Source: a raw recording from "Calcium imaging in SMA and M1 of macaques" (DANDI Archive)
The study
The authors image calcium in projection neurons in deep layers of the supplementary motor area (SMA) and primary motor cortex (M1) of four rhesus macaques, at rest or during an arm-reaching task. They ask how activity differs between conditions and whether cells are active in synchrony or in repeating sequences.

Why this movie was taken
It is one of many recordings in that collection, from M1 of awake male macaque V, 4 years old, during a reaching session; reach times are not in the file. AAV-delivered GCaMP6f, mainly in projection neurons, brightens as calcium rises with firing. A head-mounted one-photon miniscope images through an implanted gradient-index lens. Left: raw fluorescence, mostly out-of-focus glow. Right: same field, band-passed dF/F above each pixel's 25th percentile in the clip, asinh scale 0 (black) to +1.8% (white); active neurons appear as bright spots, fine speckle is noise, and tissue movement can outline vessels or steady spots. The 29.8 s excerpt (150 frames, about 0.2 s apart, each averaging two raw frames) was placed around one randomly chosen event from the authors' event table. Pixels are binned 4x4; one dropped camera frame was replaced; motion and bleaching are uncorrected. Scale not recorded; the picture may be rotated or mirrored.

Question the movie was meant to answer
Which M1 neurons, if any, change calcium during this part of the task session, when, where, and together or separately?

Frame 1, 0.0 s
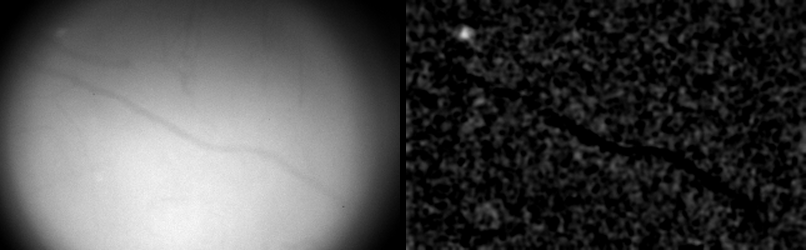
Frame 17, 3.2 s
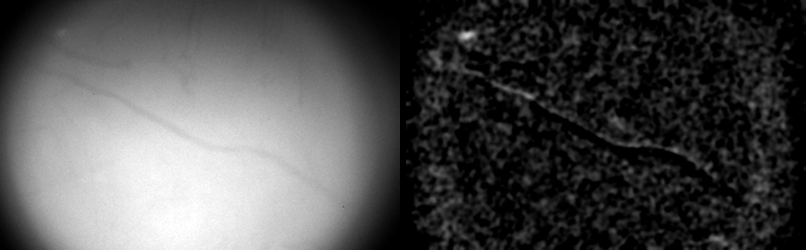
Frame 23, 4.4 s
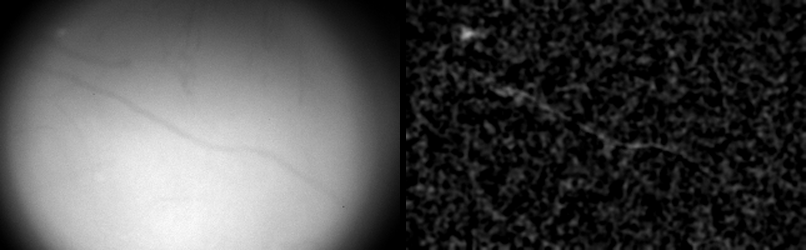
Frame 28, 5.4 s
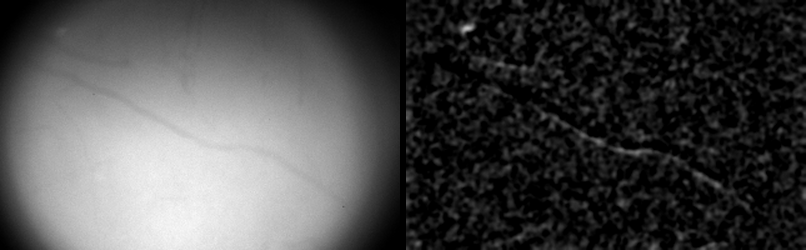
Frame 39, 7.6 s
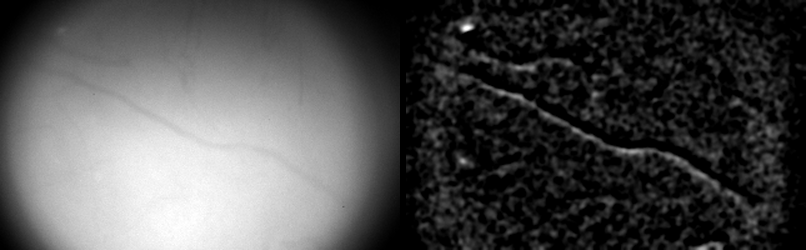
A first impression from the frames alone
Field-wide fluorescence rises recur about every 4.3 s, with one weak cycle. The notes record large rises near 3.4, 7.6, 16.0, 20.4, 24.6 and 29.0 s (1.4 to 2.4%), and a rise under 1% near 12 s, exactly where the rhythm predicts one. Each goes up within a few frames and mostly fades in one to two seconds, which suits GCaMP6f in many unresolved cells and processes. A trial-like population rhythm is the attractive reading (inference). Rhythmic light, depth, breathing or blood-volume change is possible. The margin haze does not decide: a band-pass filter gives such a ring for any brightening that stops at the lens edge. The weak cycle argues mildly against a fixed mechanical or electronic clock.

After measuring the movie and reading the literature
Whole-field glow pulses about every 4.3 seconds
In one 30-second clip from a monkey's motor cortex during a reaching session, the whole blurred field brightened by a few percent six times, about 4.3 seconds apart with one weak cycle; a flickering lamp alone does not explain it, but whether nerve-cell calcium, blood or small depth movements cause it, and whether it follows reaches, was not testable.

Not tested, because the data are absent: whether pulses follow reaches, whether they vanish without a calcium sensor, and whether this monkey shows them at rest. So the cause is inferred.

The pulses are real. All six named ones are present, at 3.4, 7.6, 16.0, 20.4, 24.6 and 29.0 s, with a weak bump near 12 s. Peaks are 4.0-4.4 s apart, yet random pulses with a minimum gap look as periodic in 5.2% of simulations, so a rhythm is suggested, not shown. Peak size is 1.4-2.3% or 2.1-3.7%, depending on the display decoding. Frame averaging, contrast and the replaced frame cannot create them; the short excerpt, chosen around a cell event, cannot fix a period.

Nearly the whole field rises together: one mode holds 98.8% of smoothed variance. That would suit a flickering lamp. I simulated lamp-only movies with the measured motion and noise. They give spatial deviations of 0.6% that do not repeat between clip halves; the real movie gives 5.0%, repeating at r 0.83. Lower right out-gains lower left in 6 of 6 pulses, and a small segment on a vessel out-gains expectation in 6 of 6. In-plane motion explains at most 0.37%. At least part of the signal therefore comes from tissue, in this clip.

The second session of this monkey is less tidy. It deviates more than a lamp would (5.4 against about 0.5%, r 0.80), but its hot segment is positive in only 5 of 8 pulses and the left-right difference in 3 of 8. I cannot prove it is the same spot: automated matching disagreed with landmarks picked by eye.

Calcium or blood? Fast rises and decays near a second suit GCaMP6f in unresolved cells. But in the second session the vessel shadow lightens about 0.8 s after brightening; in the main clip it does not. Mouse GFP work shows blood can imitate activity. Depth shifts remain possible.

The large pulses repeat loosely in 1 of 5 other movies, with regularity no better than chance (p 0.44). Two task clips fluctuate without the rhythm; two rest clips are quieter but from another animal and area. The pace would fit the task described for monkey Q, though the paper does not list V as reaching.

The source passages I read do not report the diffuse signal, which is filtered before cell extraction. The nearest opened paper reads diffuse endoscopic signal in mouse striatum as collective spiking. I put reach-paced bulk calcium at about 53%, blood or depth at 35%.

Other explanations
1. Blood volume or oxygenation, body pressure, or small depth shifts dominate: about 35%. For: the hot segment lies on a vessel; in rec_16120191 vessel shadow depth falls with dF (r -0.66, about 0.8 s later), and at the hot segment with r -0.64 at 0.4 s. Against: in the main clip shadow depth hardly changes (+0.24% of its depth per 1% dF, r 0.29), and 0.2-0.4 s rises are fast for neurovascular coupling (established knowledge). Pressure or depth changes could be that fast. The tests disagree between 2 sessions, so this stays open.
2. LED or camera gain alone: about 3%. For: 98.8% of variance is one mode nearly proportional to brightness. Against: lamp-only simulations. A lamp or screen-light component riding on a tissue signal is not excluded, and a non-uniform fixed background was not simulated.
3. Breathing or another bodily rhythm: about 6%. 4.3 s is slow for an awake macaque's breathing (established knowledge); intervals and shapes vary. No respiration record.
4. Endogenous slow rhythm independent of trials: about 3%. Untested.

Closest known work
Nearest opened: PMC6338468 (passages). Endoscopic calcium imaging in mouse striatum shows a widespread neuropil signal read as collective spiking. Same: diffuse endoscope signal. Different: species, region, cell type, no reach cycle. What is left as new is only a description of field-wide pulses in 2 clips of one macaque's M1, cause untested.
PMC12192352 (opened; source): same animals, single cells modulated at target or movement onset; no field-wide signal in passages read.
PMC12119086 (opened, passages): GFP in mouse cortex changes with blood occlusion at locomotion onset, comparable to activity sensors; supports rival 1.
PMC10622145 (opened, passages): macaque M1 intrinsic imaging in reach-to-grasp, movement-locked reflectance plus an abrupt change attributed to motion; no calcium indicator.
PMC8211867 (opened, passages): two-photon calcium in reaching macaques; one-photon for landmarks in passages read.
PMC8382832 (opened, passages): macaque V1 microendoscopy, cells after spatial filtering.
PMC6557893 (opened, passages): mouse motor cortex one-photon premotor activity.
PMC6493772, PMC4956408: search openings only, not opened.

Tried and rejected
One registration call failed on a library argument. Part of a check stopped on a numerical error after main and rec_16120191 results. Noise could not decide the gamma direction: both decodings look linear; hot-segment gain is 17.2 and 19.9% under the inverse decoding too.
Identity of the hot segment between sessions: dropped to a possibility. Its shift (63,11) resembles that of a vessel bulb picked by eye (63,5), but automated matching gave 0 px for the whole image (lens edge) and 17-19 px locally.
Hot segment against nearby controls, unregistered: higher in 6 of 6 main pulses, 5 of 8 in rec_16120191. In the main clip registered shadow depth at that segment is flat (0.03% of depth per 1% dF), so its extra gain is not seen as a shallower shadow; I have not reconciled the two measures.

